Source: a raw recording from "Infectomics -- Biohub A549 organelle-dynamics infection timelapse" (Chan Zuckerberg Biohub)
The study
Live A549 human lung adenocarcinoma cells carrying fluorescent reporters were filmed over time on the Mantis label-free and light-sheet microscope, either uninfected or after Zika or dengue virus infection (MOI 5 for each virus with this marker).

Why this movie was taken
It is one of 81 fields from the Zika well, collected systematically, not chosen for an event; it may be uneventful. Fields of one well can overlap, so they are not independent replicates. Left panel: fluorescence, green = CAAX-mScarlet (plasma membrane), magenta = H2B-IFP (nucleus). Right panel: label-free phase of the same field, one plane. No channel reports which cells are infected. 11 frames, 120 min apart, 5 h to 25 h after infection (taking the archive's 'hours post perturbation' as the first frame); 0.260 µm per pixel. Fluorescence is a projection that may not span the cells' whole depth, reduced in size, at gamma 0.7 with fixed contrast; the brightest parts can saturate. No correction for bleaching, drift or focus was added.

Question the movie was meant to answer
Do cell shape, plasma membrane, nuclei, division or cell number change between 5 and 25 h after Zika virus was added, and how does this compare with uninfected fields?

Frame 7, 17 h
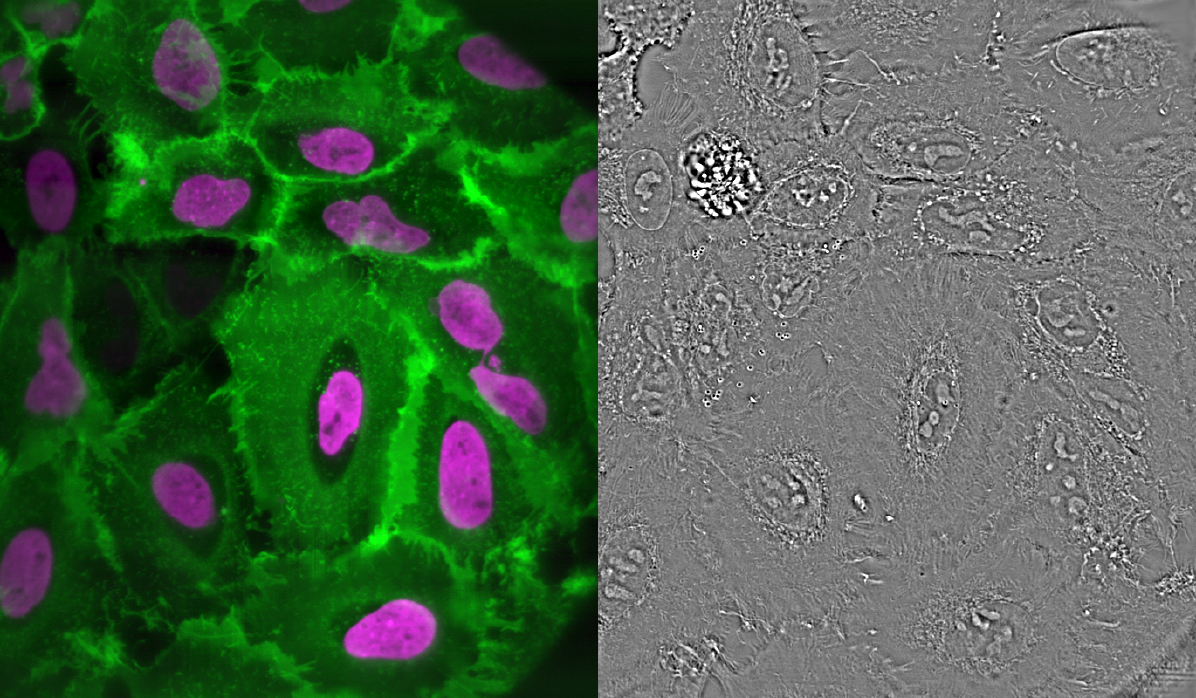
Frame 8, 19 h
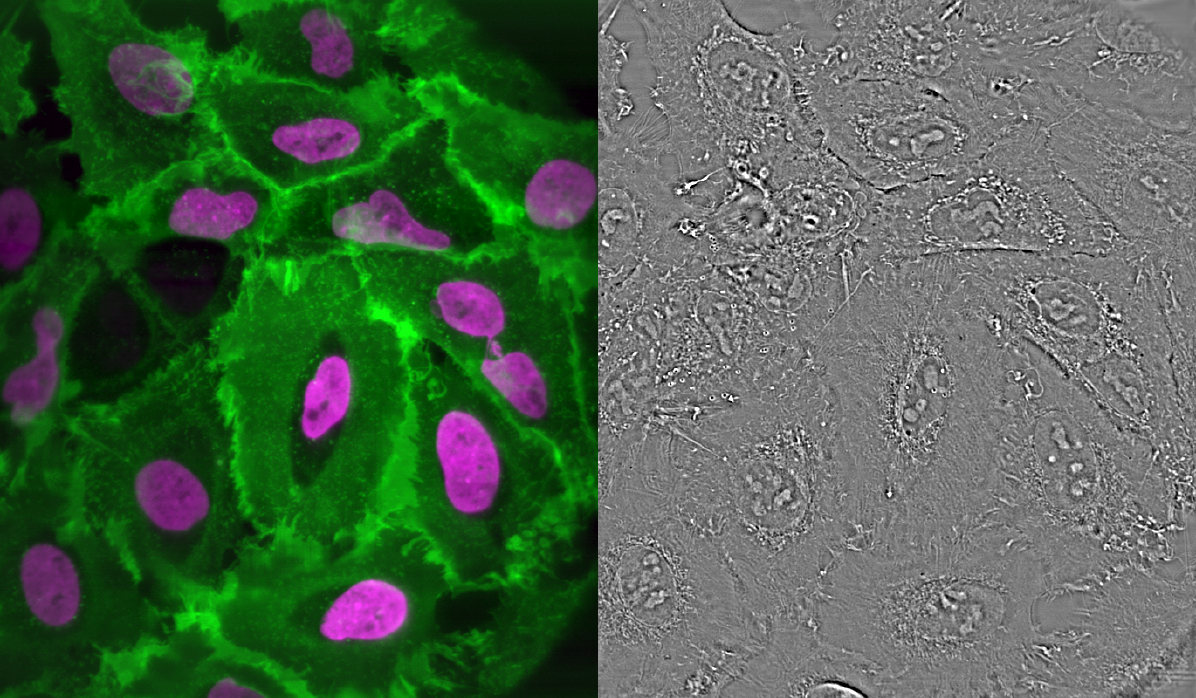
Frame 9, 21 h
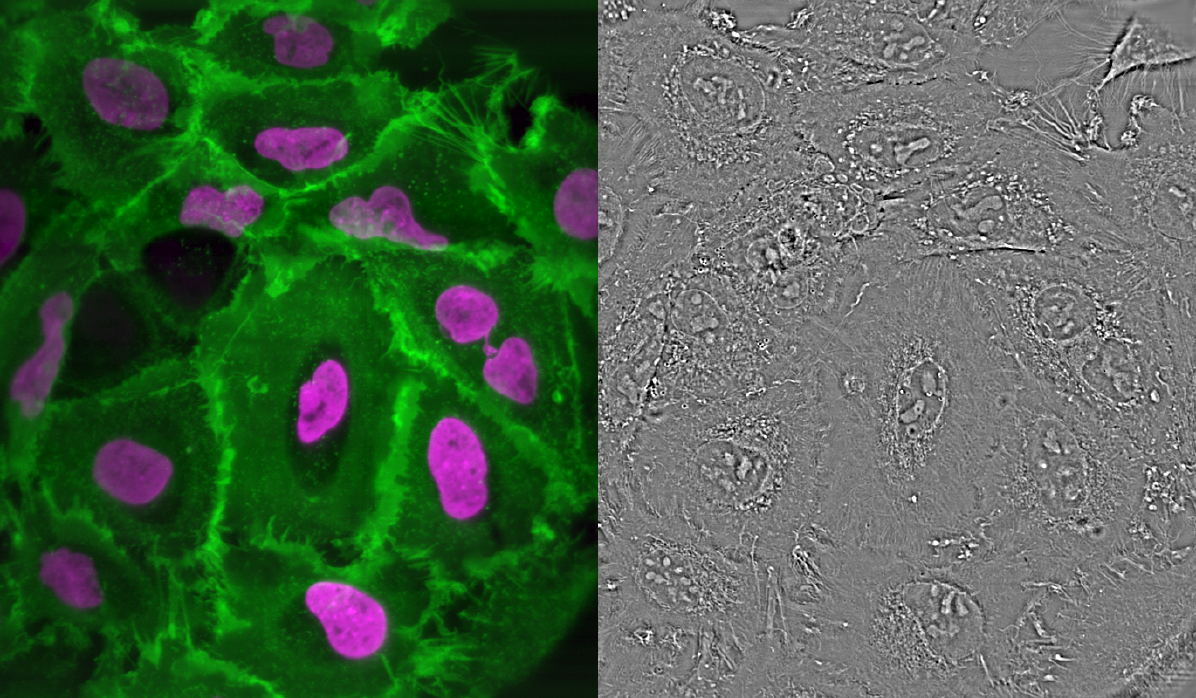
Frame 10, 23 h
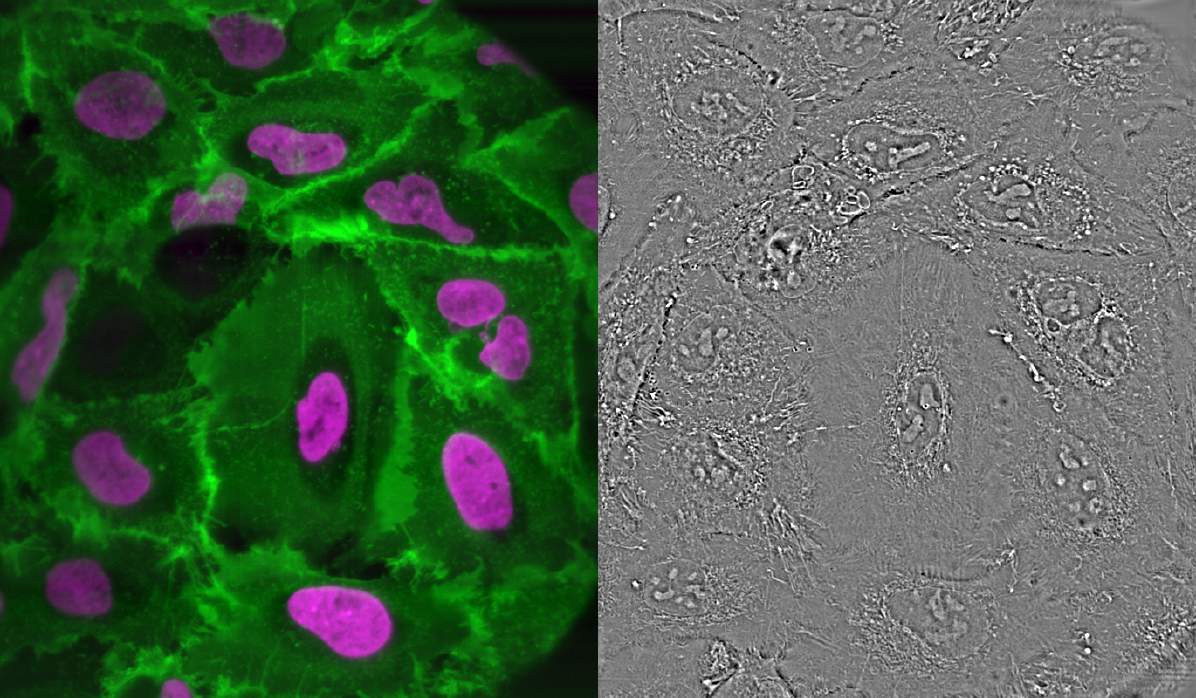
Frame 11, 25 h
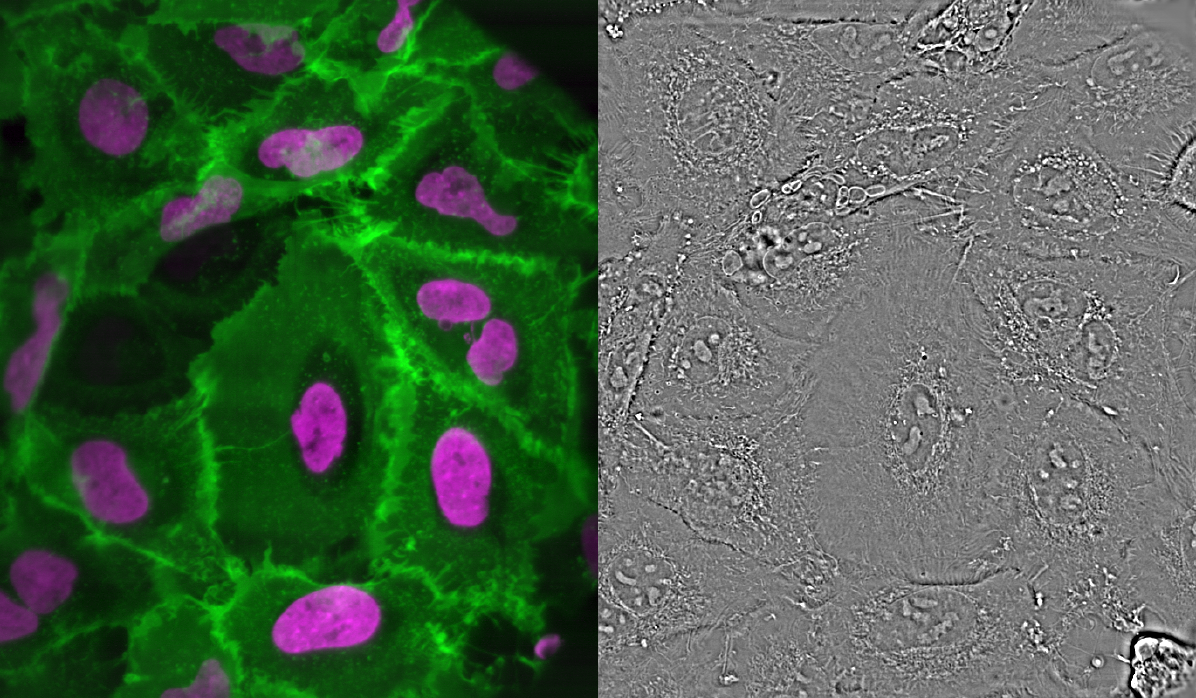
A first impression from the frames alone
Rimmed bodies and a coarse inclusion gather beside the cleared corpse and against neighbouring nuclei. Frames: the knobbly body of 17 h is replaced by scattered bright phase fragments at 19 h. From 21 h rimmed bodies lie along the neighbour's nucleus, and a coarse inclusion presses on the weakly labelled daughter, whose nucleus looks bent around it by 25 h. Known: epithelial cells can engulf apoptotic pieces. Inference: sharing of corpse pieces between neighbours, which could also pass on viral material. Vacuolation is the main alternative.

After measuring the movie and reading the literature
Rimmed bodies appear beside a dead cell
In one Zika-well movie, after a single cell died, bright-rimmed bodies appeared around one neighbour's nucleus and a lump of debris lay against the next cell, but nothing in the film shows that either came from the dead cell or is inside a living one.

The tests that would decide this (depth sections, lysosome marker, corpse label, viral stain) cannot be run on these images. What follows is one death site in one of six movies.

A cell in the upper left dies between 15 and 17 h and becomes a knobbly, high-contrast body with one H2B dot. At 19 h fragments are scattered. "Cleared" is not shown, as phase is one plane and the corpse may have left it. From 21 h a neighbour has about 6-7 closed, bright-rimmed ovals, rising to about 10 at 25 h, along its nucleus and edges. They are sharp in three successive frames and no such chain is seen at 17 h.

What they are is open. Eight of ten measured interiors are at or below the frame median, but only five of ten below their own surroundings. Phase is flattened so that even nuclei look hollow, so a pale centre does not rule out solid cargo. One of two radial profiles gives a shallow membrane-marker ring, and eight of ten ellipses show none. The projection mixes membranes above and below, so even that ring could be coincidence. I favour membrane compartments or clefts between cells (about half), with engulfed pieces next.

The coarse inclusion is real. It overlies the daughter's nucleus at 23 h and the bright neighbour's at 25 h; a single plane and a projection cannot say whether it is inside either. An uninfected field also has a knobbly clump over living cells. Both daughters' nuclei were lobed by 15-17 h, before the inclusion came, so bending by it is not shown. Yet the upper nucleus becomes more indented by 23 h (solidity 0.93 to 0.82, partly clipped), so some deformation is possible.

Virus-linked vacuolation remains a rival. Cells in one Zika and one dengue movie are ringed by contiguous, mostly darker vacuoles, and I saw none in two uninfected movies. The chain seen here did not recur in five other movies (0 of 5) or at three corpse or clump sites viewed closely (0 of 3), but my detector found only a minority of the known bodies, so this is not evidence of absence.

Uptake of dying cells by epithelial neighbours is known, including infected ones (PMC10837083). Zika-induced vacuoles are known too. The record has no paper. What is left is an unlabelled single case: order and nearness are seen; origin, uptake and viral transfer are untested.

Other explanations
1) Rimmed bodies are engulfed apoptotic pieces: about 30%. For: order, nearness, ring-like pieces at 19 h. Against: the knobs at 17 h look bright and filled, these look hollow; but the flattened phase also makes nuclei look hollow, so this is weak. 2) Early virus-linked vacuolation: about 15%. For: one cell in Zika 006001 from 19 h and one beside a corpse in dengue 001000 at 23 h are ringed by vacuoles, with more such cells in their last frames; none seen in 2 of 2 uninfected movies. Against: those are contiguous and mostly much darker (detected interiors 46-111 below background at those sites for most hits; 3-44 below or slightly above here by the same detector). Ellipse values on three 006001 vacuoles did not reproduce the difference, because the ellipses were misplaced. 3) Artefact of focus, drift or splicing: under 5% for the existence of the bodies. 4) The inclusion deforms the nucleus: about 20%; lobing precedes it but deepens as it nears. 5) Passing on of viral material: untestable here.

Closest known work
Nearest: PMC10837083 (opened, passages): neighbouring enterocytes engulf Salmonella-infected dying enterocytes in neonatal mice, shown with LAMP1, TUNEL and EM. Same idea of neighbour uptake of dying cells; differs in pathogen, tissue and proof. What is left as new here is only one unlabelled candidate in Zika-exposed A549 cells. PMC7448217 (opened, passages): airway epithelial cells engulf apoptotic cells; no virus. PMC3485219 (opened, passages): phagosomes with an apoptotic-cell model in smooth muscle cells, with a plasma-membrane marker lost over time. PMC9555206 (opened, passages): Zika vacuoles as a sign of paraptosis in neural progenitors. PMC9431523 (opened, passages): kinetics of Zika damage in A549; no engulfment in the passages returned. PMC7048872 and PMC4329815 (abstract openings only): uptake of dead-cell debris by macropinocytosis; enlarged macropinosome vacuoles.

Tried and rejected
Threshold-and-fill ring counter: 0 at 21-23 h, 1 at 25 h; rejected. Ridge-based counter: weak; the uninfected hits I inspected were mostly nucleoli, and a main-movie hit 65 µm away was a faint H2B-rimmed bleb or micronucleus. Ellipses on 006001 vacuoles were misplaced. The claim in my earlier draft that most interiors are at or below their surroundings was wrong (5 of 10), and a CAAX-lined membrane was overstated (1 of 2 profiles). Drift: phase shift under 1 px between frames may just reflect fixed dust.

